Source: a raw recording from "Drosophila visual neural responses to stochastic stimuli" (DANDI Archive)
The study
The authors image neurons of the motion-detection circuit in the optic lobe of living flies by two-photon microscopy during visual stimulation. They alter ion channel expression in single cell types to ask how the timing of inputs to the direction-selective T4 (light edges) and T5 (dark edges) cells affects speed tuning. T4 is excited by Mi1 and Tm3 and inhibited by Mi4 and CT1.

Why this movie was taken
It is one of many recordings across genotypes, including controls. This female carries RNAi against the calcium channel cacophony in Mi4; T4 and T5 express GCaMP6f (brighter when calcium rises). Left: fluorescence, fixed contrast. Right: dF/F against each pixel's 25th percentile in this clip, from -51.9% (black) to +600.2% (white). The clip covers 0 to 59.69 s in 195 frames, each averaging 4 raw frames (about 0.31 s, assuming the stated 13 Hz; a series header says 3 Hz). It is the first 780 of 12762 raw frames. Stimulus content and times and the scale are not stored. Earlier motion correction can leave black margins and jumps; horizontal stripes or uniform flicker are probably stray stimulus light. The clip was not chosen for its content and may be uneventful.

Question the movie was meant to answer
Does T4/T5 calcium signal change during the session in this genotype, and if so where and when?

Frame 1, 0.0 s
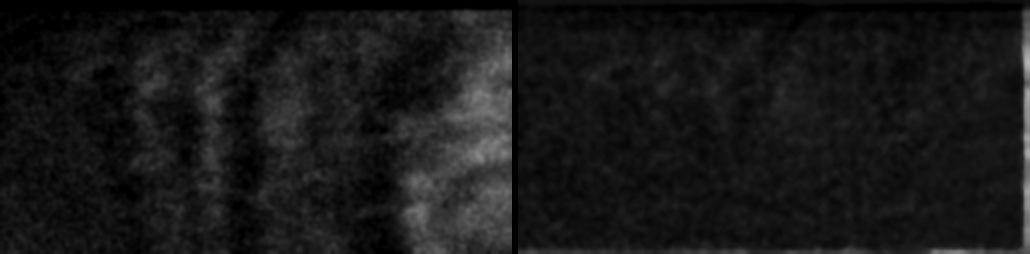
T4 and T5 cells, the fly's first strongly direction-selective neurons, are close to their resting calcium level as the clip opens. GCaMP6f outlines parallel bands separated by darker gaps, probably the lobula plate layers where their axons terminate, next to a brighter, streaked mass that may be their dendrites or fibre tracts; single cells cannot be resolved.

From other work, each T4 or T5 subtype prefers one of four directions of motion and sends its axon to the matching lobula plate layer. A T4 dendrite compares inputs from neighbouring points in space: Mi1 and Tm3 excite it, while Mi4 and CT1 inhibit it with different timing and position, so motion one way drives calcium up and motion the other way is suppressed. Mi4 here carries RNAi against cacophony, a voltage-gated calcium channel needed for transmitter release, so its inhibition of T4 may be weaker or differently timed. T5 draws on other inputs and should be less directly affected.

The dF/F is nearly uniform and close to zero, with only faint patches slightly raised along the presumed terminal bands, so no layer is clearly responding. The bright rim is a motion-correction margin. Without stimulus times, this quiet cannot be tied to darkness, a grey screen or a non-preferred pattern.

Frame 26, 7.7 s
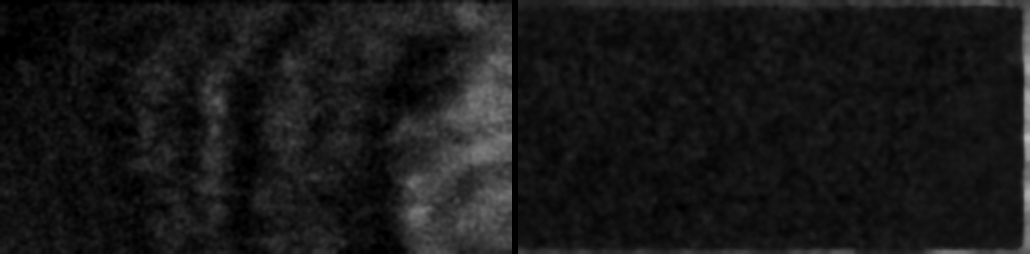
T4 and T5 cells stay near their resting calcium level through these 7.7 s, with no sustained rise in any presumed lobula plate layer or in the brighter mass beside them. The faint patches on the terminal bands at the start are gone in the next frame, 0.3 s later. That is quick for GCaMP6f, so they may be the last tail of a small transient or a slight change in depth. The fine ripples near 3.7 s coincide with a brief slide of the tissue along the layers, so they are movement rather than activity.

The quiet suggests that T4 and T5 are not being strongly driven, probably because little preferred motion is reaching them. The overall light level is flat as well, so nothing suggests that the display is changing. The quiet also gives no sign that reduced cacophony in Mi4 makes T4 fire in spontaneous bursts. A steady rise in resting calcium would be invisible, though, because each pixel is compared with its own baseline.

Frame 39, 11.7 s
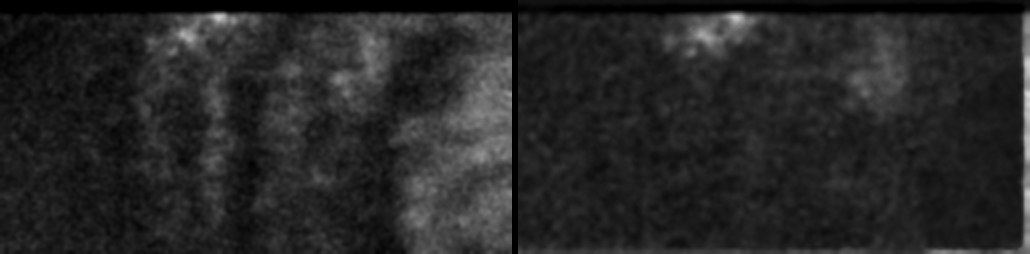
T4 and T5 axon terminals now show their first clear calcium rise, and it comes while light over the whole field is increasing. From about 8 s every layer, the mass and the dark tissue between them brighten by a similar absolute amount, lifting the dF/F by over 20 percentage points by 10–11 s. Calcium in T4 and T5 would follow the labelled bands, so this is probably stray light from a brightening display. Other recordings, including two driver controls, brighten at the same time.

Weak calcium signals appear first. Thin arcs outside the bands are lit at about 9.2–10.5 s, and small patches rise in the outermost layer and its neighbour at 9.5–11 s. The tissue mostly lies still then, so these are probably real, weak responses.

At 11.4 s GCaMP6f lights part of the band nearest the streaked mass. By 11.7 s one end of the bands farthest from it has risen several-fold. Lobula plate layers map visual space along their length, so a few neighbouring columns are probably being driven, in more than one directional subtype. The brain shifts a little, so the patch at the edge of view could partly be tissue entering; the inner patch is harder to explain that way.

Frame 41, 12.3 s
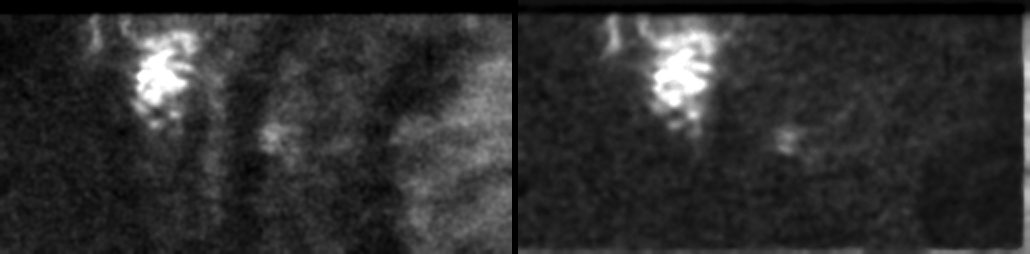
T4 and T5 terminals in the presumed layer farthest from the streaked mass are now strongly active, and the activity is travelling along the layer. By 12.0 s GCaMP6f reaches the +600% ceiling there; by 12.3 s the brightest terminals lie farther from the edge of view, while those lit first have dimmed. The neighbouring band barely changes and the tissue hardly moves, so tissue entering view no longer explains the edge patch.

Because these layers map visual space, neighbouring columns activated in turn would fit an edge or bar crossing the eye. The strong bias to one layer suggests motion near that subtype's preferred direction. The weaker patch nearest the mass shifts the same way and fades, and a small spot lights in a middle band at 12.3 s, perhaps weaker responses of other subtypes.

Thin processes light beyond the outer layer. T4 and T5 cell bodies lie in the cortex of the lobula plate and send fibres right through its layers [PMC6797552], so these are probably cell-body fibres of active cells, and the outermost band is probably the most posterior, layer 4 [PMC5582866]. The field-wide light is still above its starting level, so a bright edge driving T4 is the likelier source. GCaMP6f itself cannot separate T4 from T5.

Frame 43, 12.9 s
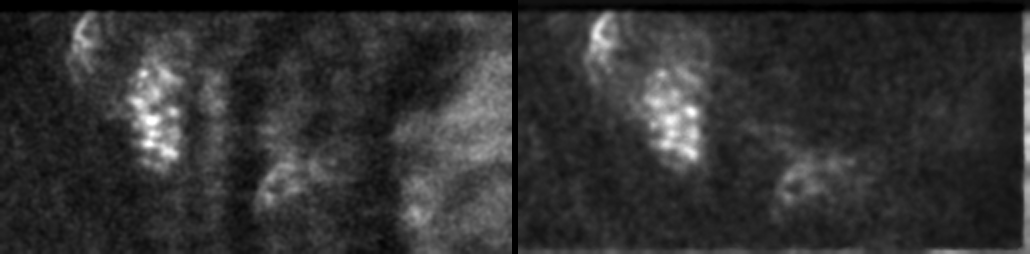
T4 and T5 terminals in the outermost presumed layer keep activating in turn, and the wave has moved further along the layer. The terminals that lit first fall to near baseline within 0.6 s while new ones brighten ahead. This argues for brief activation of successive columns rather than sustained drive. As the peak falls below the ceiling, GCaMP6f resolves into separate spots, probably single boutons or small clusters.

A middle band follows a similar course in steps: its small spot fades at 12.6 s, then a larger patch lights farther along by 12.9 s. With both layers advancing the same way, one moving edge or bar driving two subtypes unequally is the simplest reading. The layer between them stays close to baseline, so the activity remains selective.

Beyond the outer layer, the lit structure becomes a ring and then an arc. I called these neurites, but some may be cell-body rims, since GCaMP6f is largely excluded from nuclei.

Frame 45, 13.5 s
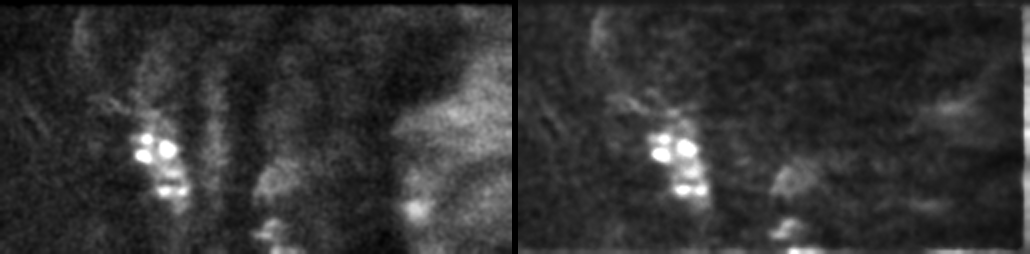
T4 and T5 terminals in the outermost presumed layer go on activating in sequence, now as a few very strong spots. Three reach the ceiling by 13.2 s and stay lit in place at 13.5 s, while a pair farther along rises from near baseline and terminals behind them fade. Because the spots stay put while activity passes between them, the wave is a handover between boutons or small clusters, not tissue sliding past. The lingering probably includes GCaMP6f's slow decay.

The middle band again advances in a step: its patch dims and new spots light farther along by 13.5 s, which still suits one moving feature driving two subtypes. The layer between rises only faintly at 13.2 s, then fades.

Beyond the outer layer the arc dims as a thin process reaching the active zone brightens, supporting neurites of successive cells. Weak patches in the streaked mass could be active dendrites or axons, but the brain is shifting slightly, so movement may contribute.

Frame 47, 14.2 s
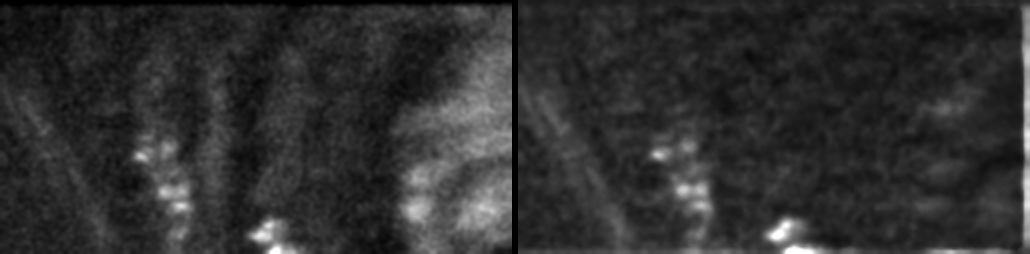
T4 and T5 terminals in the outermost presumed layer are now winding down, while those in the middle band peak. The three strongest outer spots dim from 13.5 s, and a spot just beyond the next pair lights at 13.8 s. By 14.2 s all of these have fallen well below the ceiling, with only a weak tail farther along. A fall over a few hundred milliseconds fits drive ending and GCaMP6f decaying.

The middle band's trailing patch fades as its leading spots reach the ceiling at 13.8 s, at the edge of view, and they stay bright at 14.2 s. The two layers still advance the same way, but the balance of response has shifted between subtypes, perhaps because local motion direction changed or because the imaging plane samples their terminals unequally.

Long parallel lines light beyond the outer layer. The brightest part of this zone has moved in the same direction as the terminal wave, so these are probably cell-body fibres of successively active cells. The tissue also slides along the layers, most at 13.8 s, which accounts for the altered streaks in the mass and might exaggerate some fading. The bright middle spots argue against a general loss of focus.

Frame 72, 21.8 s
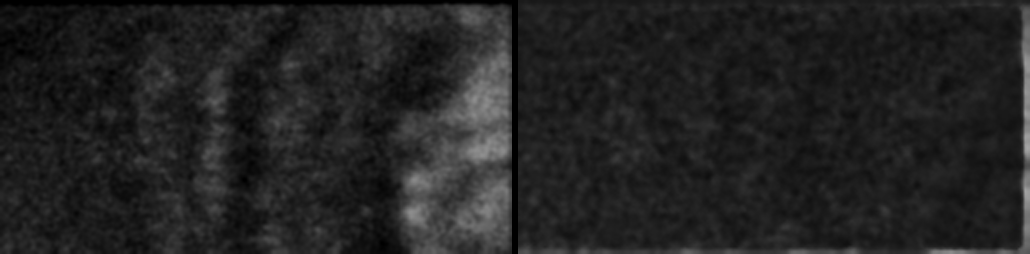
T4 and T5 terminals have returned to rest, and the strong episode has ended without a lingering tail. Within 1.2 s of the last bright frame, GCaMP6f falls from the ceiling to near the surrounding level in the middle band and from several-fold elevation in the outermost layer. The resting bands stay recognisable, so loss of focus cannot easily explain the fall. That speed fits excitation stopping, followed by calcium clearance and the indicator's own decay. At least here, reduced cacophony in Mi4 does not leave these cells persistently active.

Light over the whole field stays raised long after the terminals fall silent and begins to drop again only at about 20–21 s. A display that has brightened and then stands still would do this, and T4 and T5 would be silent because steady light contains no motion.

A few terminals show much weaker, local rises: in the outermost layer near the end where the wave began (16.6 s), farther along that layer (17.8–18.5 s), and faintly around the neighbouring layer (19.4 s). None builds into a comparable wave, and all are gone by 21.8 s. They may be weak responses or spontaneous activity. The lines beyond the outer layer fade by about 15 s, shortly after the terminals.

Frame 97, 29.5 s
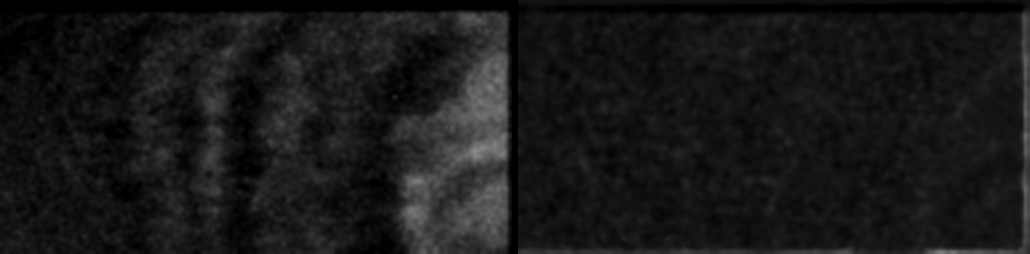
T4 and T5 terminals go through a second strong episode while light over the whole field is falling, and they are back at rest by 27.1 s. After a faint local rise at 23.1 s, GCaMP6f lights one end of the outermost presumed layer by 24.0–24.3 s, several-fold. The activity then runs along the layer in the same direction as before; by 25.8 s the first end is quiet and terminals farther along are brightest. The middle band follows, with a weak patch giving way to spots nearer the edge of view, while most of the layer between stays near baseline.

The same layers, direction and duration, about 12 s after the first onset, make a repeated moving stimulus much more likely than spontaneous activity. Now, however, the stray light declines from about 21 s to 27 s. A dark edge sweeping the way the bright one did would explain both, and would mean that T5 probably carries this wave. The return to baseline again shows no persistent activity in this genotype.

Thin processes beyond the outer layer light and fade with the terminals, as cell-body fibres of active cells should. A faint patch in the outermost layer at 28.6–28.9 s stays isolated and is gone by 29.5 s.

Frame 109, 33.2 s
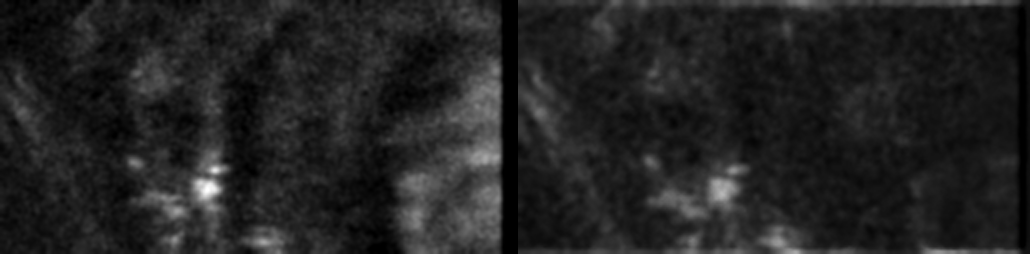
T4 and T5 terminals enter a third strong episode, but now the layer that stayed quiet in both earlier ones leads, and the activity starts from the opposite end. From 32.0 s light over the whole field rises again. At 32.9 s the first spots light at the edge of view toward which the earlier waves ran, strongest in a middle band. By 33.2 s GCaMP6f has risen several-fold in a compact cluster farther in, in the layer next to the outermost, with weaker clusters in the outermost layer.

This order already suggests travel opposite to the earlier waves. If the outermost band is layer 4, which prefers downward motion, its neighbour is layer 3, which prefers upward motion [PMC5582866]; a bright edge moving the other way, seen by T4, would fit both the new leader and the new direction. It also shows that the formerly quiet layer can respond in this genotype.

A faint patch lights separately at the far end of the outermost layer by 32.6 s, with another in the band nearest the mass by 32.9 s. Lines beyond the outer layer brighten at 32.0–32.6 s, before strong terminal activity. The tissue shifts only slightly, so they are probably fibres of cells whose terminals lie out of view, though a depth change is not excluded.

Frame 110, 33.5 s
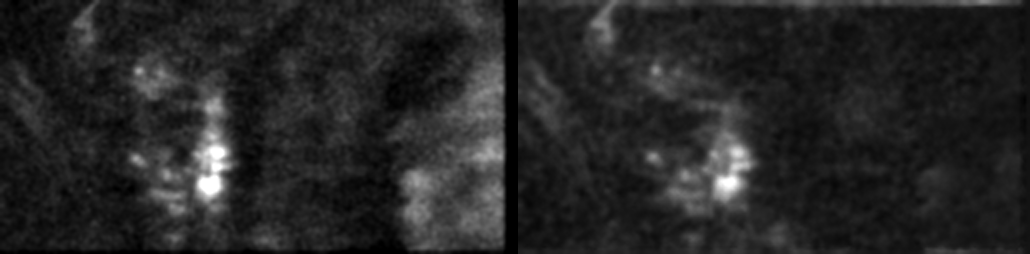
T4 and T5 terminals in the layer next to the outermost are now strongly recruited, confirming that this subtype leads the third episode. Within about 0.3 s, GCaMP6f in the first cluster climbs to the ceiling, and further spots light along the layer, with a fainter tail beyond them. The first cluster has not dimmed, so activity is spreading rather than clearly being handed on. Successive columns reached by a moving feature would explain this, but so would near-simultaneous drive with unequal rise times.

The outermost layer stays weaker: its clusters near the lead persist, and the separate patch nearer the other end brightens to well over twofold. That patch lay closer to the end of view at 32.6 s, so it is moving toward the main wave, the way this layer's own waves ran before. A fainter patch in the band nearest the mass moves the same way. A second moving feature, or columns seen at another depth, could cause this. The middle-band cluster at the edge fades.

Beyond the outer layer, the parallel lines dim as terminals brighten, while a forked process lights elsewhere. Both are probably cell-body fibres, lit in turn as different cells become active.

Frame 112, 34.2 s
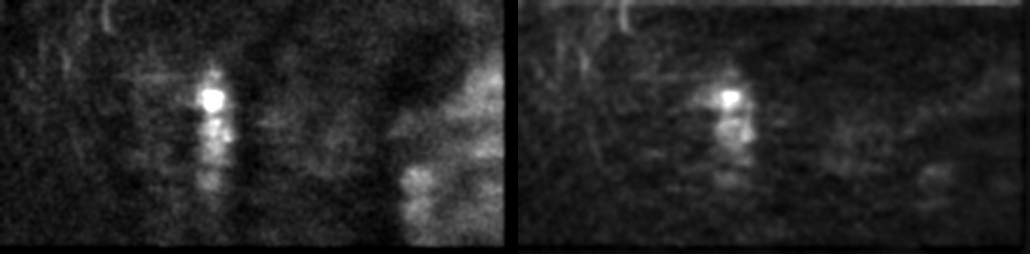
T4 and T5 terminals in the layer next to the outermost now hand activity along that layer, resolving the ambiguity at 33.5 s in favour of sequential recruitment. At 33.8 s GCaMP6f is several-fold raised along a whole chain of spots, as the first cluster falls from the ceiling and terminals ahead catch up. By 34.2 s the leading spot reaches the ceiling while the first cluster is only weakly lit. The overlap probably combines staggered drive to neighbouring columns with slow indicator decay, as expected if a moving feature reaches them in turn.

The outermost layer's clusters near the start fade over the same 0.6 s, and its opposing patch weakens but stays raised. A diffuse patch in the band nearest the mass has drifted farther against the main wave and is still weak at 34.2 s. Activity is therefore strongly concentrated in one layer, which strengthens the case for motion favouring this subtype and shows that strong layer selectivity is possible in this genotype.

The forked process gives way to a thin curved one and the mass slides a little. Movement may therefore exaggerate some fading, but it would hardly produce the ordered advance within the layer.

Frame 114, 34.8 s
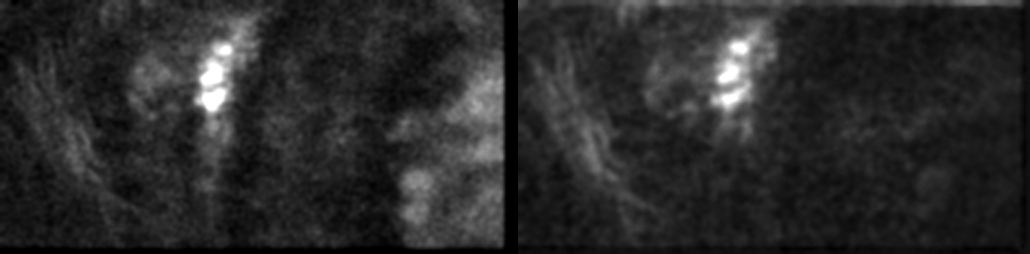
T4 and T5 terminals in the layer next to the outermost keep being recruited in order, and the active stretch has moved farther along the layer. The spot leading at 34.2 s stays in place at or near the ceiling, the next terminals ahead rise by 34.5 s, and by 34.8 s a chain of three spots is at or near the ceiling, with a weaker tail beyond it. The terminals behind fade steadily toward baseline. Because the spots hold position, neighbouring columns are probably being driven in turn, with GCaMP6f's slow decay widening the lit stretch.

The outermost layer is weaker but not silent. A few small spots rise about threefold at 34.5 s, where its opposing patch meets the main wave, then give way to a diffuse, ring-like patch beside the active chain. The weak patch in the band nearest the mass is fading, and the other middle band stays near baseline, so one presumed subtype still dominates.

Parallel lines beyond the outer layer brighten again at 34.8 s while the mass changes little, which favours cell-body fibres of active cells over a change in depth.

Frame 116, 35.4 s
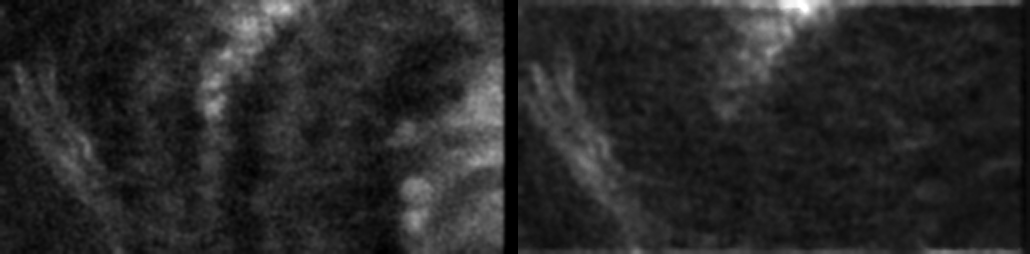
T4 and T5 terminals in the layer next to the outermost pass activity on to the edge of view, and the part of the wave we can see is ending. The three-spot chain drops well below the ceiling by 35.1 s, as terminals ahead rise in two small clusters and a diffuse tail. By 35.4 s the strongest activity is at the edge of view, while those behind are only weakly raised. This extends the ordered recruitment, and the wave probably continues in columns we cannot see. The edge peak may be inflated by the correction margin, but fluorescence itself also rises there.

The chain lost much of its signal within 0.3 s, rapid for GCaMP6f, and the tissue slides along the layers at the same moment, so movement may add to the end of drive. The outermost layer's ring-like patch fades too, and the middle bands stay quiet away from the edge.

The parallel lines persist as the terminals fade. Tissue displacements as large as this one occur elsewhere in the recording without any lines, so movement alone is a poor explanation; they are probably fibres of cells whose terminals lie outside this view.

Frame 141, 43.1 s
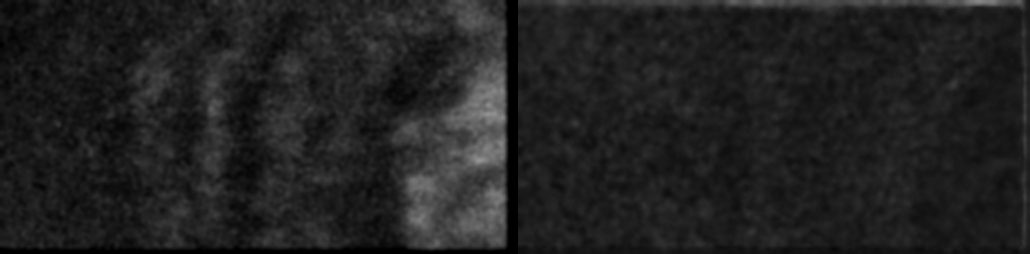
T4 and T5 terminals are back at rest by 36.6 s, about 1.2 s after the visible wave reached the edge of view, and the layers stay quiet through 43.1 s. All bands remain recognisable, so the fall probably reflects drive ending, followed by calcium clearance and GCaMP6f decay. A third full recovery again gives no sign of persistent activity in this genotype. Light over the whole field stays raised throughout, as after the first episode, which fits a bright, motionless display.

The lines beyond the outer layer outlast the terminals: the bundle thins by 36.6 s, only a short process remains at 37.8 s, and it is gone by 39.4 s. The mass changes little while the bundle thins, so these are probably fibres of cells whose terminals lie outside the view, where the wave could continue.

A small region beside the streaked mass brightens weakly at 36.6 s, peaks more than threefold above its surroundings at 38.5 s, and fades by about 40.3 s. It could be local activity, perhaps in columns just beyond the view, though its closeness to the correction margin and a tissue shift at the peak leave movement possible.

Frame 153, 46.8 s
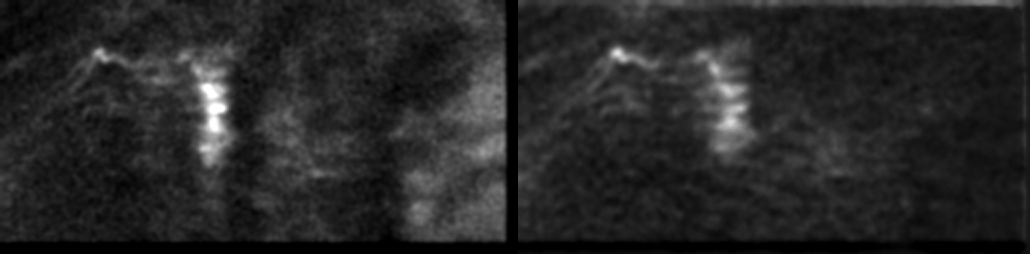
T4 and T5 terminals enter a fourth strong episode, again led by the layer next to the outermost, now with an early partner in the middle band. After rest through 44.9 s, apart from a faint local rise in the middle band at 43.7 s, GCaMP6f lights both layers at the edge of view by 45.2 s and several-fold by 45.5 s. By 46.2 s a cluster farther along the leading layer reaches the ceiling while those lit first fade; by 46.8 s a chain of spots farther still is brightest. The middle band fades to a weak, diffuse rise and the outermost layer responds only weakly.

Successive columns activated by a moving feature fit this, its direction the same as in the third episode. The onset follows that of the third by about 12.3 s, as the second followed the first, and the field was bright beforehand. That suits a regular stimulus cycle, in which a dark edge now follows the path of the earlier bright one; T5 would then be the likelier source, although the light here has not yet clearly begun to fall.

A thin process now runs from the leading terminals across the outer layer to a branching bundle. T4 and T5 cell-body fibres cross the lobula plate in this way [PMC6797552], which strongly favours fibres of active cells, although the tissue shifts slightly.

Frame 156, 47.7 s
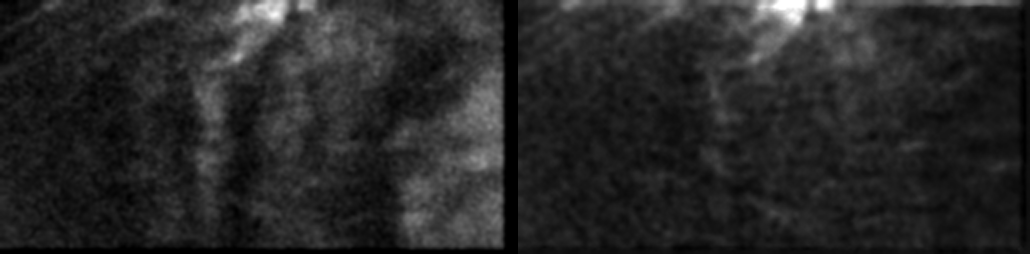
T4 and T5 terminals in the leading layer hand activity on to the edge of view within about 0.9 s. The chain dims from 47.1 s, first in the terminals behind. By 47.4 s GCaMP6f is brightest along a beaded curve continuing from the layer's end toward the streaked mass. By 47.7 s that curve is fading, while terminals or fibres at the edge reach the ceiling and the straight part is only weakly raised. The layer itself keeps its place, and the edge peak is also present in raw fluorescence, so recruitment of successive columns remains likelier than movement. The curve may be the layer bending, or axons entering it.

A weaker rise advances the same way in the middle bands, reaching more than twofold near the edge in the band nearest the mass by 47.7 s, so other subtypes are probably driven by the same feature.

The thin process to the branching bundle fades with the chain as another lights nearby, supporting cell-body fibres of successively active cells.

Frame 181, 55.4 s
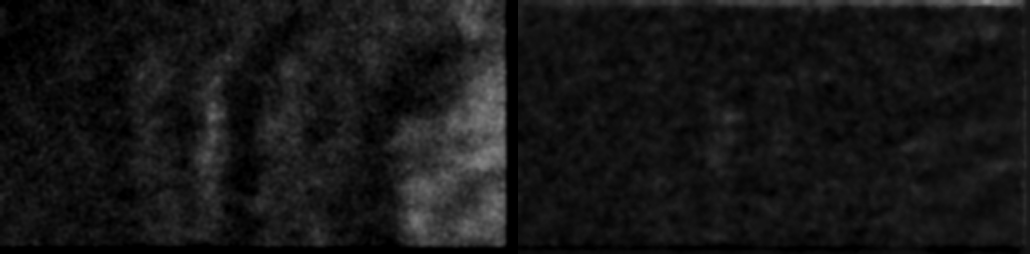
T4 and T5 terminals return to rest after the fourth wave as light over the whole field falls, and no comparable episode follows by 55.4 s. The field dims steadily from about 48 s to its opening level by 51.7 s, as if the display had been darkened. GCaMP6f at the edge of view falls from the ceiling to a faint residue within 1.2 s, leaving a weak trace along the leading layer and its curve at 48.9 s; both are near baseline by 51.7 s. Drive to these columns has probably ended, with calcium clearance and indicator decay setting the fall. After this fourth recovery, the movie still gives no sign of persistent firing with cacophony reduced in Mi4.

Only weak, local rises remain: in the straight part of the leading layer at 50.2 s and again at 55.4 s, and in its curve at 52.9 s, when a short process also lights beyond the outer layer. They do not form a sequence, so they may be spontaneous or weakly driven activity, or slight movement of this bright band.

The curve continues the resting band beside a similarly bending dark gap, which favours the layer bending over axons entering it.

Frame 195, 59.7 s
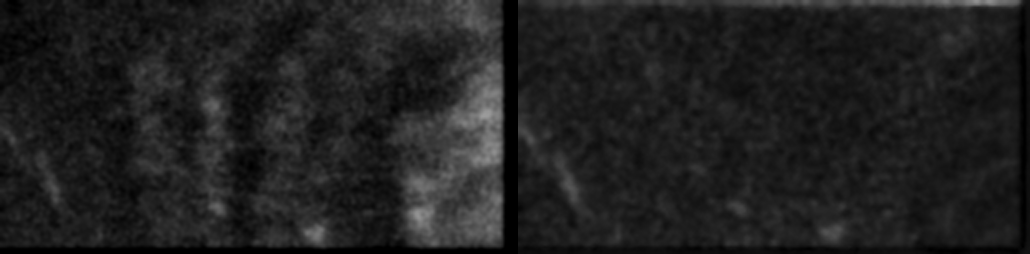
T4 and T5 terminals stay mostly at rest, but a new stimulus sweep has probably begun: from about 56.5 s light over the whole field rises again, as it did before the first and third episodes. Fine processes beyond the outer layer respond first. By 56.9 s GCaMP6f brightens along a slender process, and by 57.5 s along several more, including a branched pair that has faded by 59.1 s while the first line persists. Lines also preceded strong terminal activity in the third episode, so these are probably cell-body fibres of cells whose terminals lie out of view. They change shape and position between frames, however, so a depth shift is not excluded.

A small cluster in a middle band at the edge of view lights by 58.2 s and persists to 59.7 s, while weak spots in the outermost and neighbouring layers at 59.1 s largely fade. The first episode began over 3 s after its light started to rise, so a fifth could be starting as the clip ends.

Overall, the movie shows four strong, layer-selective episodes with full recovery. The stray light ties them to a changing display, but one recording cannot show what the Mi4 knockdown changed.

